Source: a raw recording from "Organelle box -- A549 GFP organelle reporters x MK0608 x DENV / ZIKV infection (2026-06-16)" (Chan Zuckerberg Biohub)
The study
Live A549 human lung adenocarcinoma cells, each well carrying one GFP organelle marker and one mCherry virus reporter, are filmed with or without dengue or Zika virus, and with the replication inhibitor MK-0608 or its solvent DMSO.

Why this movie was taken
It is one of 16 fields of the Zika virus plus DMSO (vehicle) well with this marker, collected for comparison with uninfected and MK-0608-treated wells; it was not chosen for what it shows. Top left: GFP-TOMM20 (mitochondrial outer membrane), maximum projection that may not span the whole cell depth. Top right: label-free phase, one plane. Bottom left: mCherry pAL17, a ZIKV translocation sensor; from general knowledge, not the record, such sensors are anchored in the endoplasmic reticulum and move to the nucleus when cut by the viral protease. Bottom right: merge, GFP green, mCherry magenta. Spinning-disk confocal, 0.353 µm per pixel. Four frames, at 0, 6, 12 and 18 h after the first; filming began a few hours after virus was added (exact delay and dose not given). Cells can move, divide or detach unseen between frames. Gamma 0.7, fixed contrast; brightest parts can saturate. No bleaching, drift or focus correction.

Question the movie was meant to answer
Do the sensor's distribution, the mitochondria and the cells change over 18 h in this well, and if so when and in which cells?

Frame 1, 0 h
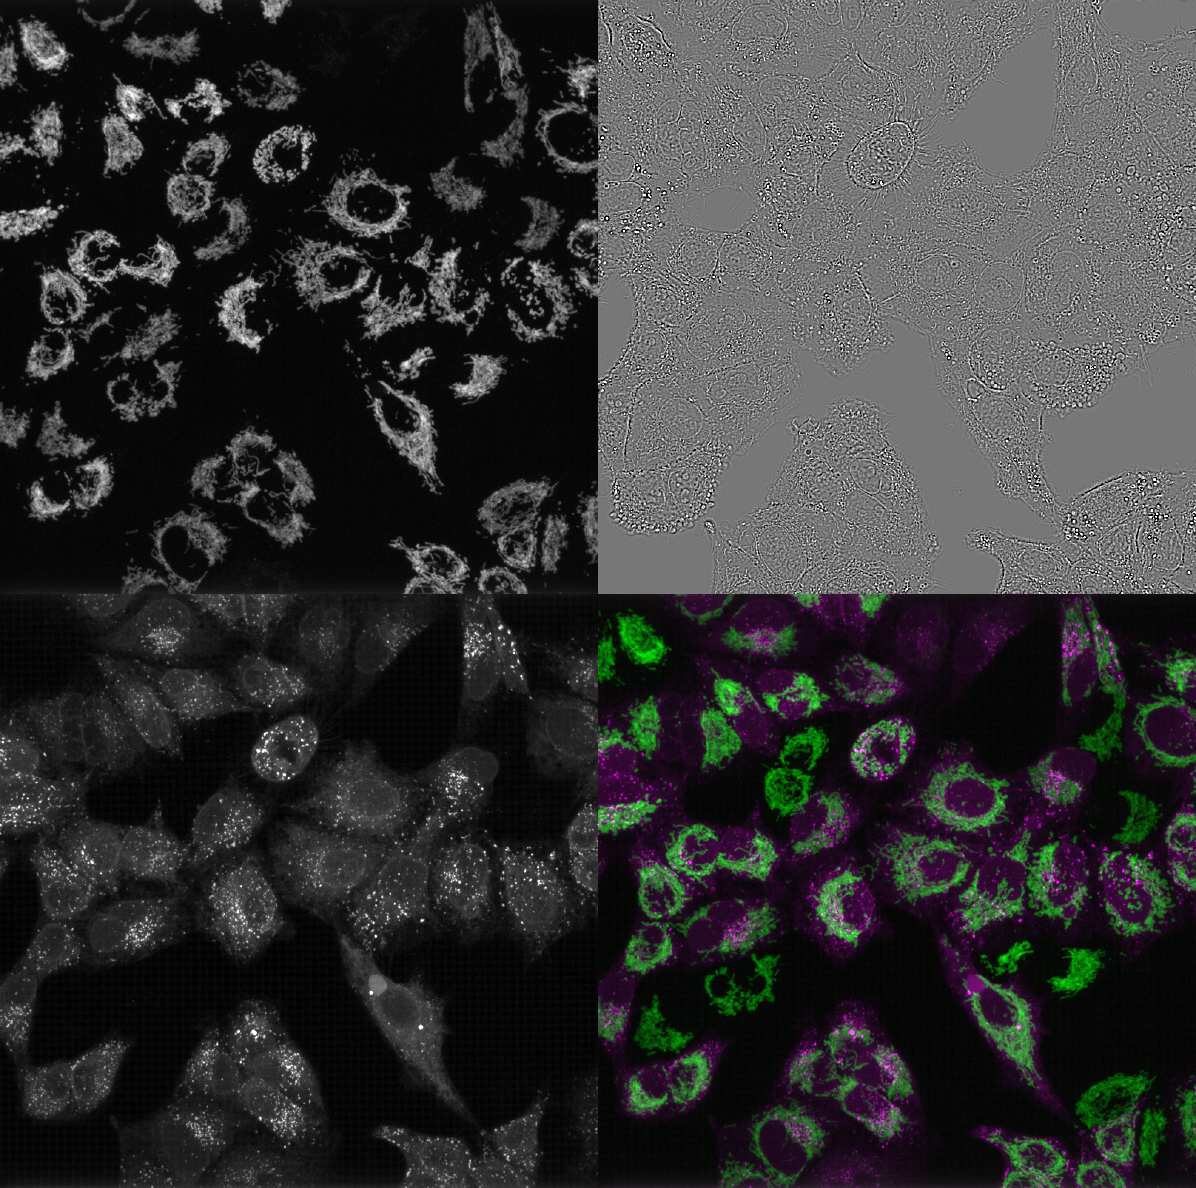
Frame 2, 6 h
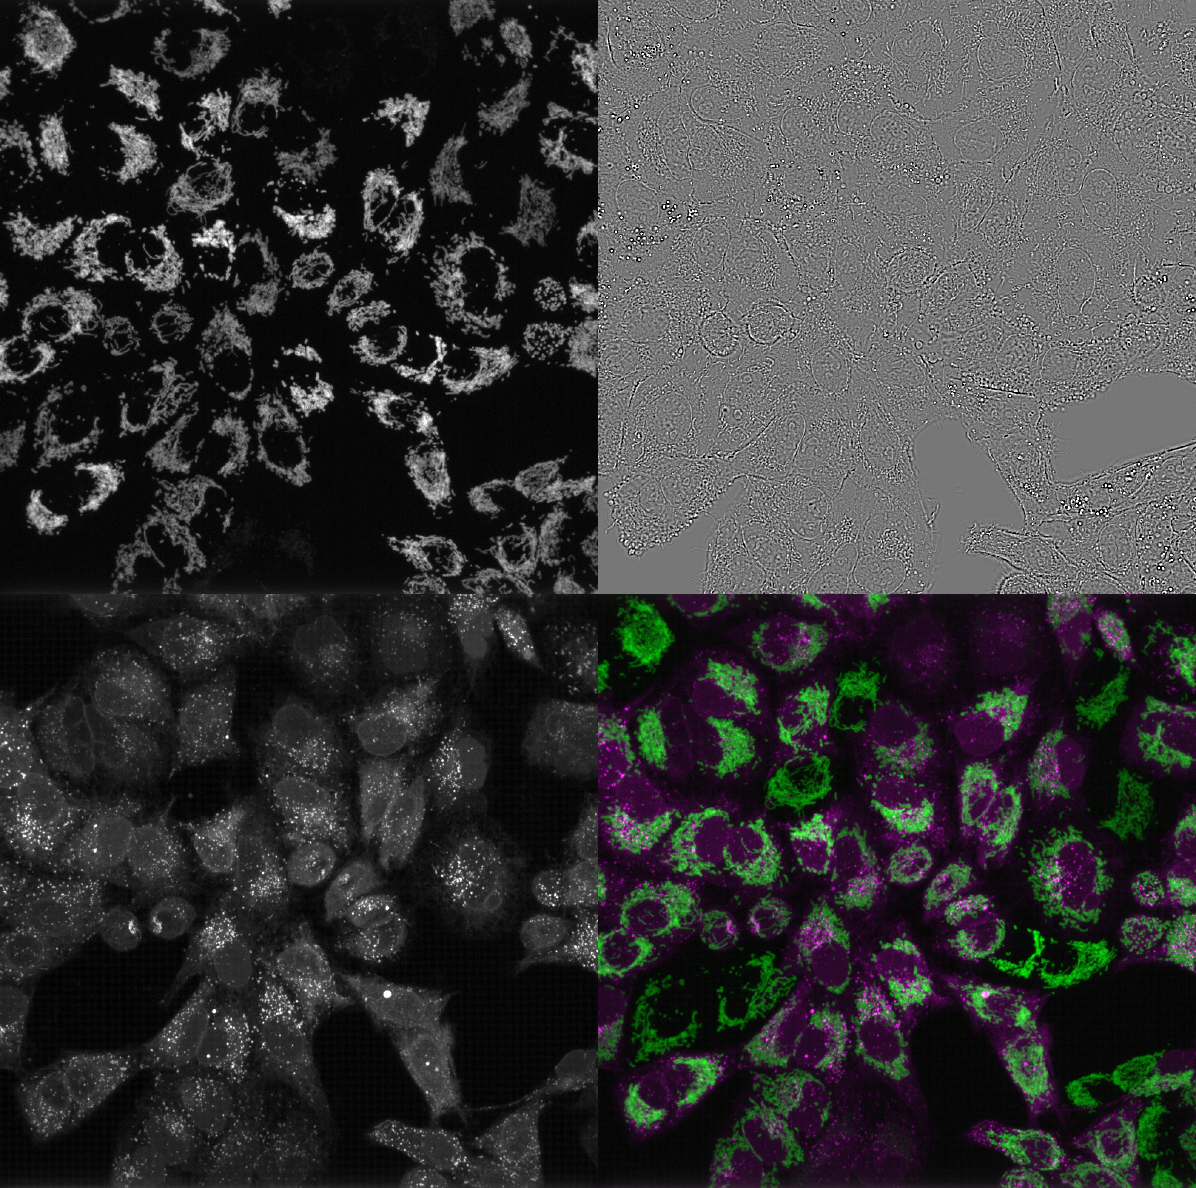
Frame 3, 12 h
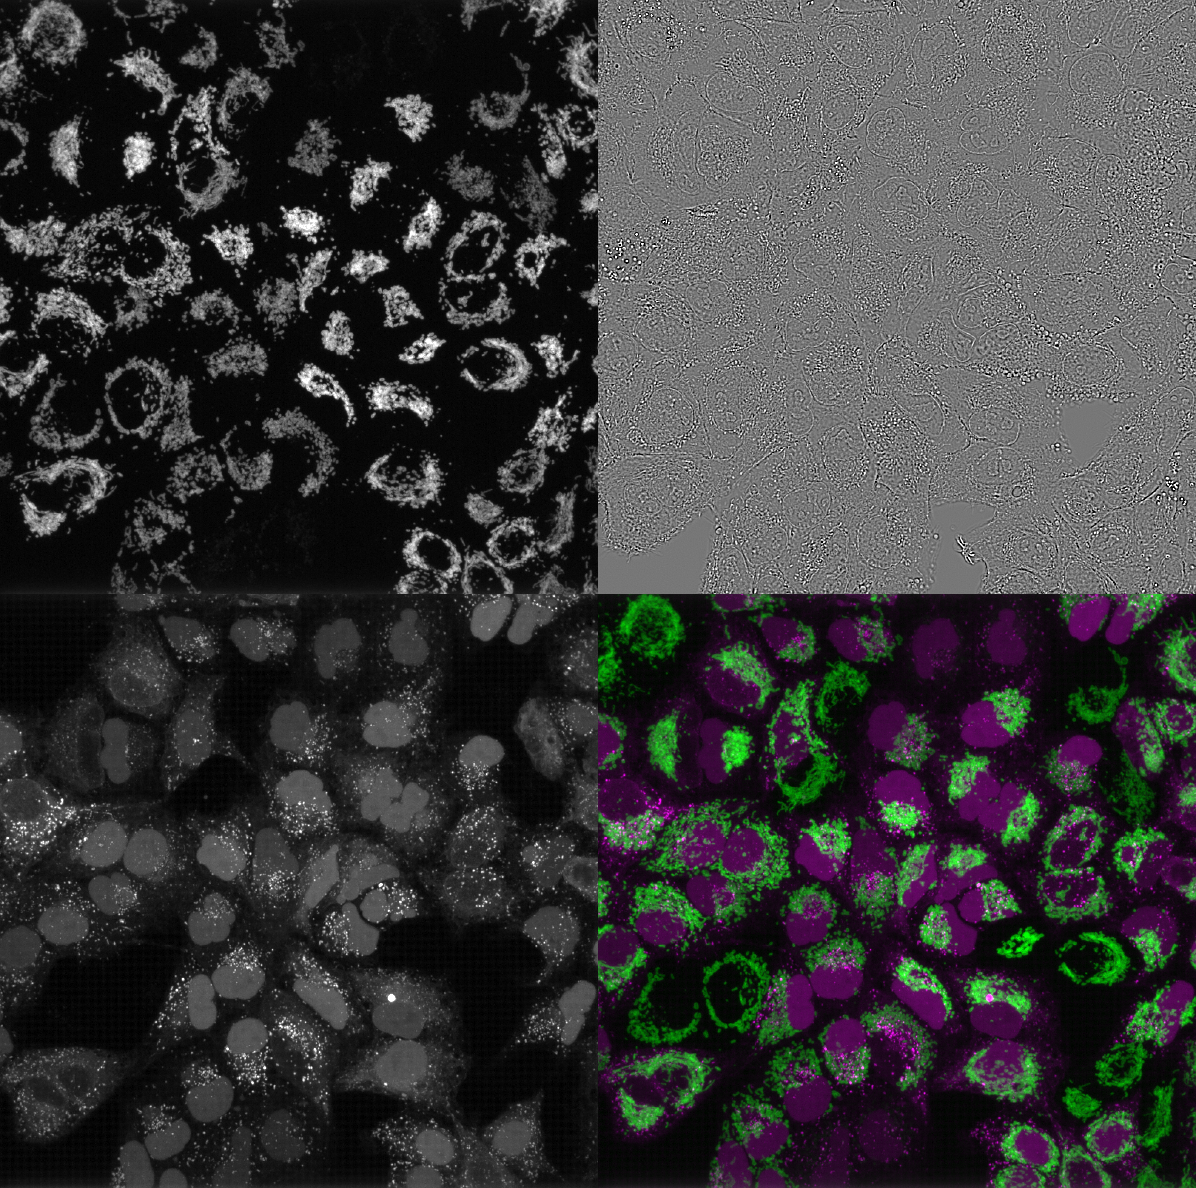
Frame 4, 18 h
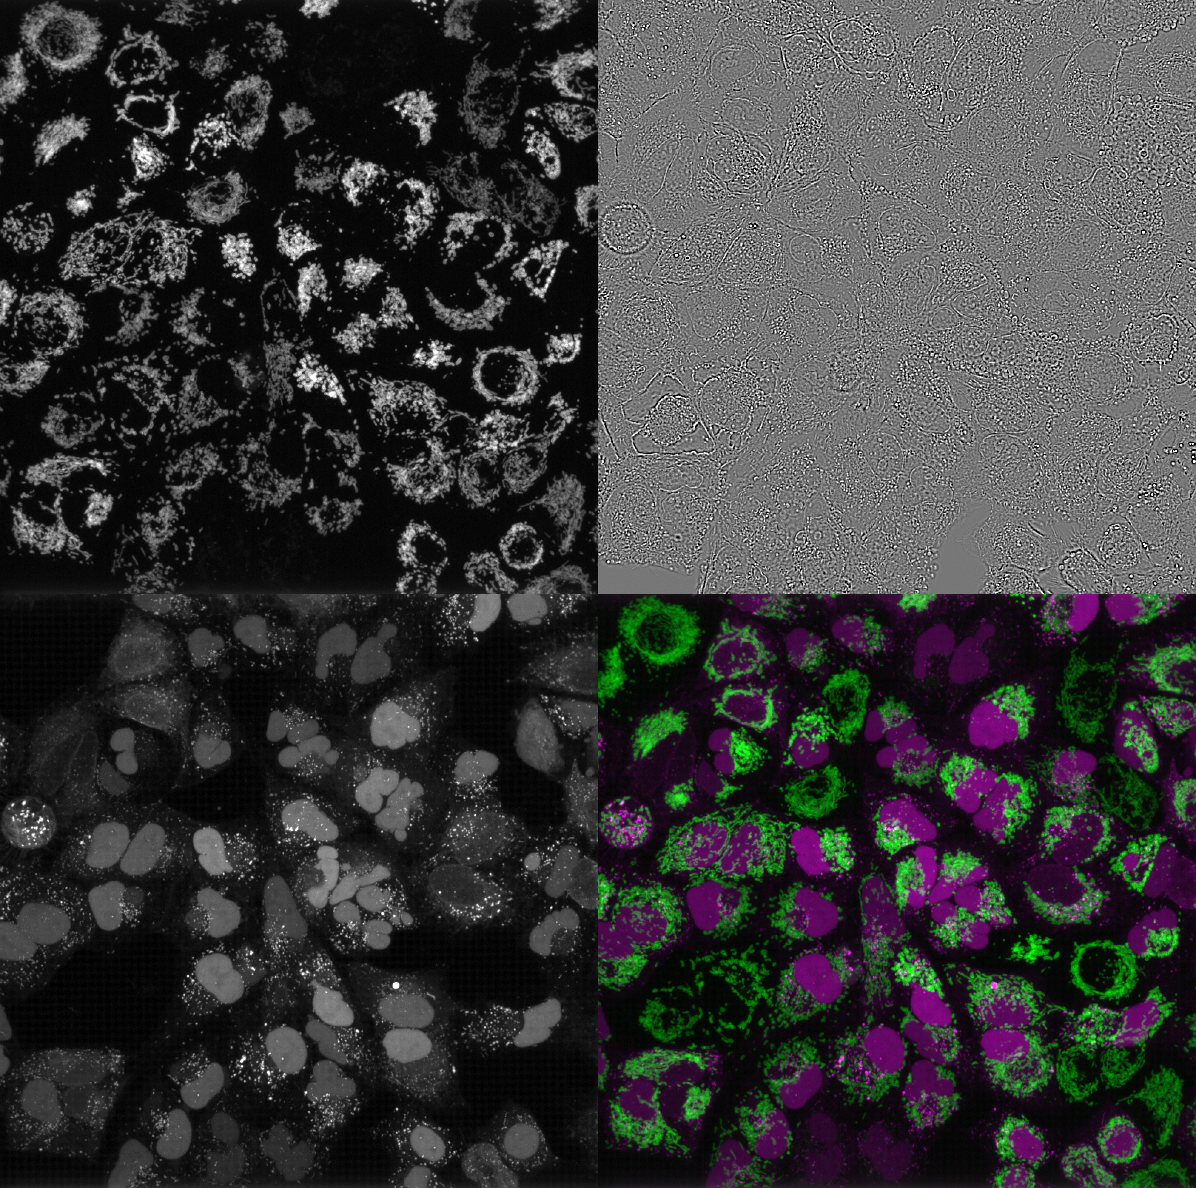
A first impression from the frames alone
Filled nuclei seem to go from single bodies to several rounded lobes within one 6 h interval. Seen: at 12 h each position holds one large oval or elongated filled nucleus beside a mitochondrial cap; at 18 h several small rounded sensor-filled bodies lie beside a similar cap. Identity rests on position and neighbours. The cytoplasm stays spread and the lobes stay smooth and bright, which does not look like classical apoptotic collapse. Inference: perinuclear replication compartments or a cytoskeletal cage may pinch the nucleus; mitotic slippage or failed division giving multilobed or micronucleated cells would look much the same, and would mean infected cells enter a mitosis they cannot finish. Whether the bodies are connected cannot be seen in a projection.

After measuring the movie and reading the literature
Lobed nuclei: one likely division, one pre-existing
In a Zika-infected culture, one of two nuclei that seemed to break into rounded pieces within six hours probably belonged to a cell that divided unseen, the other was already lumpy beforehand, and uninfected cells of the same kind also have lumpy nuclei.

The decisive tests could not be run: no frame catches a mitosis, nothing labels chromosomes or cell borders, and my automated shape measure failed in uninfected cells. What follows is 1 of 2 cells, with cause untested.

The first reader saw two Zika-infected A549 cells whose sensor-filled nuclei seemed to go from one body to several between 12 and 18 h.

Seen, cell A: one smooth nucleus and one mitochondrial cap at 12 h; at 18 h two sets of rounded bodies with two caps on opposite outer sides. The sets differ in sensor level (0.161-0.174 against 0.208-0.219) but are uniform within a set. Their areas, 124 and 132 um2 against 235 before, and mitochondrial area, 197 against 210 um2, fit two daughters but would also fit a rearranged single cell. Inferred, about 0.75: the cell divided unseen and its daughters have lobed nuclei. That does not support a mitosis that cannot be finished, although failed cytokinesis is not excluded.

Seen, cell B: lobed before. The sensor rim outlines a lobed nucleus at 0-6 h, and it is three-lobed at 12 h. The additional 18 h body is half as bright and beside separate mitochondria, so it probably belongs to another cell; projection can put it there.

Lobed nuclei are visible in 2 of 2 other infected DMSO fields and 1 of 1 infected MK-0608 field, but also in both uninfected fields opened, clearly in DMSO, where nuclei with two or more lobes sit beside a mitochondrial cap. Filling by the sensor makes lobes easier to see, so an apparent rise is confounded with detection.

Among 15 cleanly outlined nuclei none split; solidity fell by 0.05 or more in 4 and rose as much in 2, and the largest falls may be outlining errors. Against the view that division produces lobes, an adjacent, possibly sister, pair here stays smooth, as do small paired cells in C5_13. Notches beside mitochondrial caps fit a one-sided replication compartment, as described for Zika in A549 (PMC13288479), but no viral marker is imaged.

The record has no paper. Nearest opened: PMC5180086, abnormal mitoses and micronuclei in Zika-infected neural progenitors with mock controls; PMC8699624 instead found normal spindles and cytokinesis in infected SNB19 cells. What is left as new is one probable division of a sensor-positive A549 cell. Whether infection causes its lobed daughters needs a histone label, short intervals and blinded counts in uninfected wells.

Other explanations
1. Interphase pinching by a perinuclear replication compartment or cytoskeletal cage. For A about 0.15. For: 18 h nuclei with a notch beside the mitochondrial cap, and published one-sided Zika replication clusters in A549 (PMC13288479). Against in A: two caps, two brightness groups. For notched nuclei elsewhere it is plausible, but a deepening over time was not reliably measured and no viral marker is imaged.

2. Mitotic slippage or failed cytokinesis giving one multinucleate cell. About 0.08 for A. Against: two brightness levels and two separated caps. Not excluded, as borders are unlabelled.

3. Overlap of nuclei of separate cells in projection. About 0.7 for B's dim extra body; low for A (an immigrant would have to replace none of the neighbours).

4. Apoptotic fragmentation. About 0.02 for A. Against: smooth lobes and retained mitochondrial networks. Clusters of small balls in C5_13 at 18 h may be dying cells.

5. Detection bias: before filling, nuclei show only as faint rims, so lobing seems to appear with filling. Strong for B and for any rise over time; it cannot explain A, whose nucleus was already filled and single at 12 h.

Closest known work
Nearest: PMC5180086 (opened, passages read): live H2B-mCherry imaging of Zika-infected neural progenitors; more abnormal mitoses than mock, with lagging chromosomes, micronuclei and multipolar division. Same: defective nuclei after division in infected cultures. Differs: progenitors, 24-72 h, chromosome label and mock counts. Left as new here: at most one A549 cell whose sensor was already nuclear and which probably divided.

PMC8699624 (opened, passages read): Zika viroplasm toroidal and microtubule-organised in SNB19; the few mitotic infected cells had normal bipolar spindles and cytokinesis, with S-phase arrest. It argues against a general Zika mitotic defect.

PMC13288479 (opened, passages read): Zika and West Nile replication vesicles cluster on one side of the nucleus in A549, with vimentin and microtubule cages. Same cells; passages read do not measure nuclear shape.

PMC13517270 (opened, passages read): Zika NS3 alone builds a compartment beside the nucleus; no lobing in the passages read.

PMC10766649 (opened, passages read): SUN2 links nucleus and cytoskeleton in flavivirus replication, including A549; no lobing in the passages read.

PMC2851613 (not opened, abstract): in HeLa, micronuclei form after mitosis and nuclear buds also arise in interphase; no virus.

PMC4350100 (not opened, abstract): YB-1 knockdown gives lobulated nuclei through defective reassembly after mitosis; no virus.

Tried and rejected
Automatic nucleus segmentation with solidity in six movies: rejected as a comparison. Overlays showed it merging puncta, cytoplasm and neighbours; in uninfected fields it takes cytoplasm for 'filled' objects, so its low solidities there are meaningless in either direction. Seeded region growing merged several nuclei at 12 h; only 15 were used, and its 18 h outlines of cell A merge across the groups, so A's areas come from a check. My earlier reading that some nuclei became indented over time is withdrawn as a measurement, because some 12 h outlines may include the cap. No blinded count was made and rim-only nuclei are hard to score, so no infected versus uninfected rate is given.

Processing: the GFP is a maximum projection; the mCherry panel probably also combines depths (not stated). Projection can make overlapping nuclei look like one multilobed nucleus and hides whether lobes connect; it could have produced B's extra body and could hide a bridge in A. Six-hourly sampling hides the event. Splices, saturation or drift do not explain it: neighbours stay recognisable and nuclear grey levels are well below saturation. Gamma was undone for levels.

